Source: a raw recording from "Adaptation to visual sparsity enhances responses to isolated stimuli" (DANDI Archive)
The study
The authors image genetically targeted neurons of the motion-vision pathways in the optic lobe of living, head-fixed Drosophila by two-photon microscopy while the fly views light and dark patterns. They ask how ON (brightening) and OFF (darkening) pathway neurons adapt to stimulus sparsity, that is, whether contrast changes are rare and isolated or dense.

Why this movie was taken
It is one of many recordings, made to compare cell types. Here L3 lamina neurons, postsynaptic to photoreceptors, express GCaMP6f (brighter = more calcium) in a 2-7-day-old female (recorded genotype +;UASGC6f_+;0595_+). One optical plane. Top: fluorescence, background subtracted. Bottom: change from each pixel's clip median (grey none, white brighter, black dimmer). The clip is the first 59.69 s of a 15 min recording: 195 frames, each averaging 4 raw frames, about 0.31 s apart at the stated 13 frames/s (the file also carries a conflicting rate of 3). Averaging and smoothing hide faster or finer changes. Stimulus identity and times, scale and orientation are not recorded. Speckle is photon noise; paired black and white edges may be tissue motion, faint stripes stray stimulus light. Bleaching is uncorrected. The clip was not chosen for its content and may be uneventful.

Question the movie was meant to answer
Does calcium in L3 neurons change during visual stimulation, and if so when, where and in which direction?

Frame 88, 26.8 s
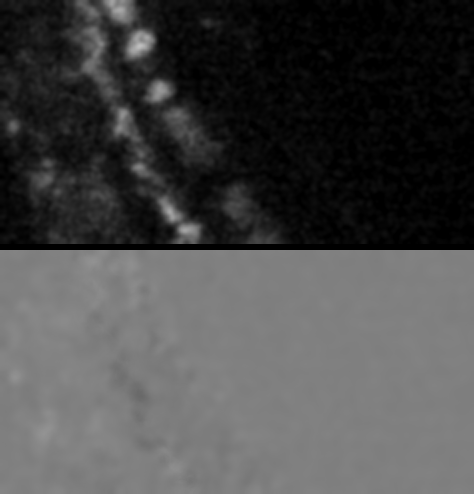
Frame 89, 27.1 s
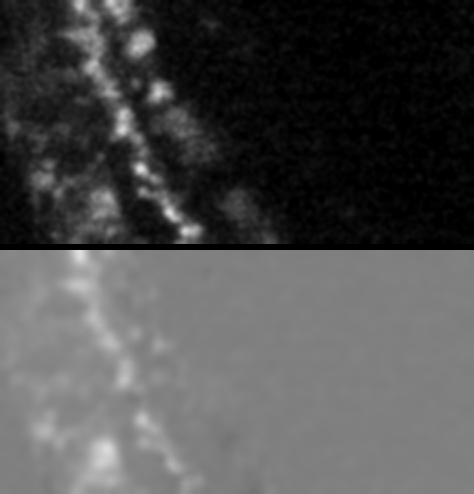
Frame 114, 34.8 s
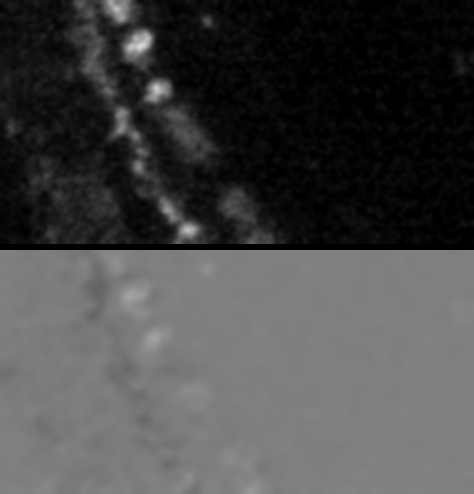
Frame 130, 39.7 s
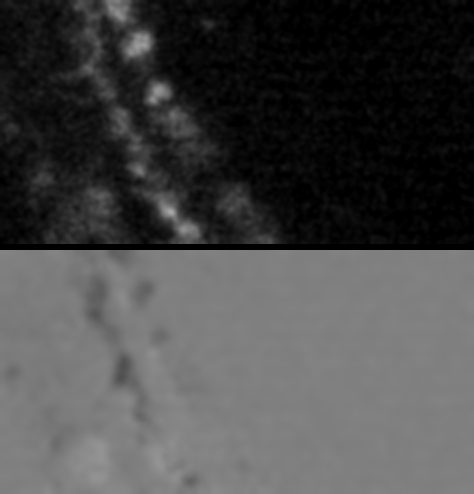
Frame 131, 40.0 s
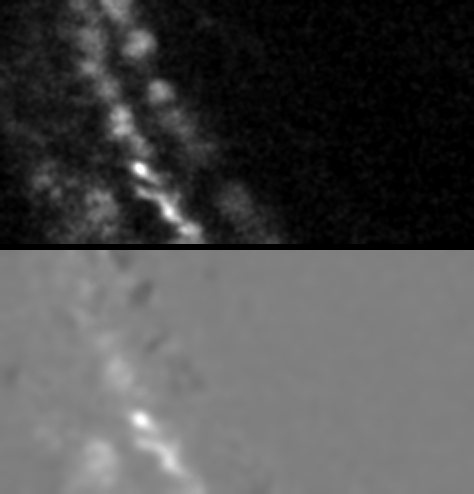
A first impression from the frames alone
Four calcium waves cross the row in both directions and at two apparent speeds. Seen: the upper terminals lead near 27 s and 56.6-57.5 s; the lower terminals lead near 40 s and 46.2-47.1 s. Two crossings take about one frame interval (0.3 s), the other two about 0.7-0.8 s. The empty-field grain does not fall to its dark level with the waves, as it does for the early whole-row highs. Established: L3 is columnar, so neighbouring terminals view neighbouring points in space. Inference: dark bars of different speed or orientation probably release columns from histamine inhibition in turn. Reversal of order argues against conduction or fixed latency differences. The early highs and the waves would then be two stimulus epochs, giving a dense-versus-sparse comparison in the same terminals.

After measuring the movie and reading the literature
Moving patterns sweep across fly lamina neuron terminals
Four brief calcium rises run along a row of fly visual nerve endings, twice down and twice up, and the same four events recur within about a second of the same times and in the same order in three other flies, so they most likely follow something moving on the screen rather than activity spreading through the tissue.

What cannot be tested comes first: there is no stimulus log, no receptive-field map and no raw-rate data, so the cause is inferred from repetition across flies.

L3 neurons sit one per column of the fly eye, so a row of their terminals is a line through visual space, and anything moving on the screen should reach neighbouring terminals in turn. The first reader saw four such sweeps.

The sweeps are there. In 4 of 4 events half-rise times change steadily along the row, with hand-placed or automatic regions and with or without registration. The upper terminals lead near 27 and 57 s, the lower near 40 and 46 s. Two crossings take about 0.35 s and two about 0.75 s. The clip averages four raw frames into 0.31 s samples. Averaging blurs every terminal alike, so it cannot make an order that reverses, but the short durations are interpolated, and wave 1 (rho 0.84) is only modestly above quiet windows, where 1 of 32 reached 0.78. Seven full-field rises in the same regions span 0.09 s or less. Empty-field grain stays at its grey-screen level during the sweeps, as the reader said.

Repetition points to the screen. Two more L3 flies and one L5 fly show the same four events, and all run down, up, up, down: 16 of 16 fly-by-wave tests. Event times agree to within 0.4-1.0 s, not exactly. Some data are weaker: one wave in fly 3762 is clear only after registration, wave 1 in fly 3907 shows no order by peak frame, and both movies move. Two flash rises in 3907 also had large, scattered spans. Mi1 and Tm1 clips are not locked to this one, but their schedules differ. Tissue-borne waves or fixed delays would not reverse in the same sequence in four animals. The shared opening of flashes and sweeps looks like a routine probe block; that is inference.

Part of the reader's account goes too far. Nothing shows that the patterns are dark. L5, an ON-pathway cell, also rises in the sweeps, though during flashes L3 runs against screen light in 3 of 3 flies and L5 runs with it in 1 of 1. Histamine is background knowledge. Two physical speeds are not needed, and wave 4 is not reliably slow. A dense-versus-sparse comparison has no support here.

A published L3 study with moving OFF edges realigned each terminal's peak before averaging, and the columnar map is stated in another. Only the direct view of the reversing order is left as new. The source abstract does not mention it; its full text was not available. The finding is sound and ordinary.

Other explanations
1. Conduction or spontaneous spreading waves: against, order reverses within each fly and the sequence of signs repeats in 4 of 4 flies. About 0.02.
2. Fixed latency differences between terminals: against, order reverses; main-movie flashes span 0.09 s or less. Contrary data: two rises in 3907 gave larger spans (-0.35 and -0.12 s, s.d. 0.27 and 0.24 s; that movie has motion jumps), and L5 has a constant bias up to 0.11 s. About 0.01.
3. Raster timing: cannot reverse order; one raw frame lasts 1/13 s. Below 0.01.
4. Tissue motion or focus: main movie same registered and unregistered. Movies 3762 and 3907 drift or jump, so they are weaker replicates. About 0.02.
5. Screen light reaching the detector: against, the row rises by about 850 raw units in the main movie, while the whole empty-field mean varies by 3, and wave correlation with it is only 0.19. A small patch of the empty field did reach 10-12 at frames 93 and 129 from about 6. Below 0.01.
6. Dense versus sparse epochs (the reader's last inference): no support found; the early block is whole-field alternation shared by 4 of 4 flies. Cannot be excluded without the log. About 0.1.
7. Different physical speeds rather than orientations: not excluded. About 0.25.
8. Edges rather than bars: not excluded. The lowest terminals stay near -0.3 to -0.4 from wave 3 to wave 4 in 1 of 4 flies (main).

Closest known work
Nearest, PMC11450186 (opened in part): moving OFF edges at 30 deg/s shown to flies with GCaMP6f in L2 and L3 axon terminals; mean traces were made 'after aligning the response peaks of each axon terminal', which implies that terminals respond at different times. Same: cell type, compartment, indicator, moving stimulus. Differs: the order along the row is removed by alignment, not shown in the passages read. What is left as new is only the direct view of that order, reversing between sweeps, in 3 L3 flies and 1 L5 fly.
PMC8967382 (opened in part): states the columnar retinotopic map, L1-L3 depolarising to light offset, sustained L3 signals, and L1 terminal responses to moving ON edges. No row-wise order in the passages read.
PMC8371135 (opened in part): full-field flashes and bar-mapped receptive fields for Tm9, a downstream cell with L3 input.
PMC7485980 (opened in part): L2 terminals with light and dark full-field flashes; no moving bars in the passages read.

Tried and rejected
A first registration call failed on an unsupported argument and was rerun. My earlier wording that peak frame and cross-correlation were independent confirmations was too strong: they use the same traces, and peaks tie in wave 1 of movie 3907. My earlier statement that L3 flashes never show order was too broad: movie 3907 gave spans of -0.35 and -0.12 s in two rises, with large scatter. The two-speed split repeats only partly. The long depression of the lowest terminals does not repeat. Mi1 and Tm1 are not locked to the main clip. Ten searches gave no open copy of the source paper. Not possible: raw-rate timing, stimulus log, receptive fields.

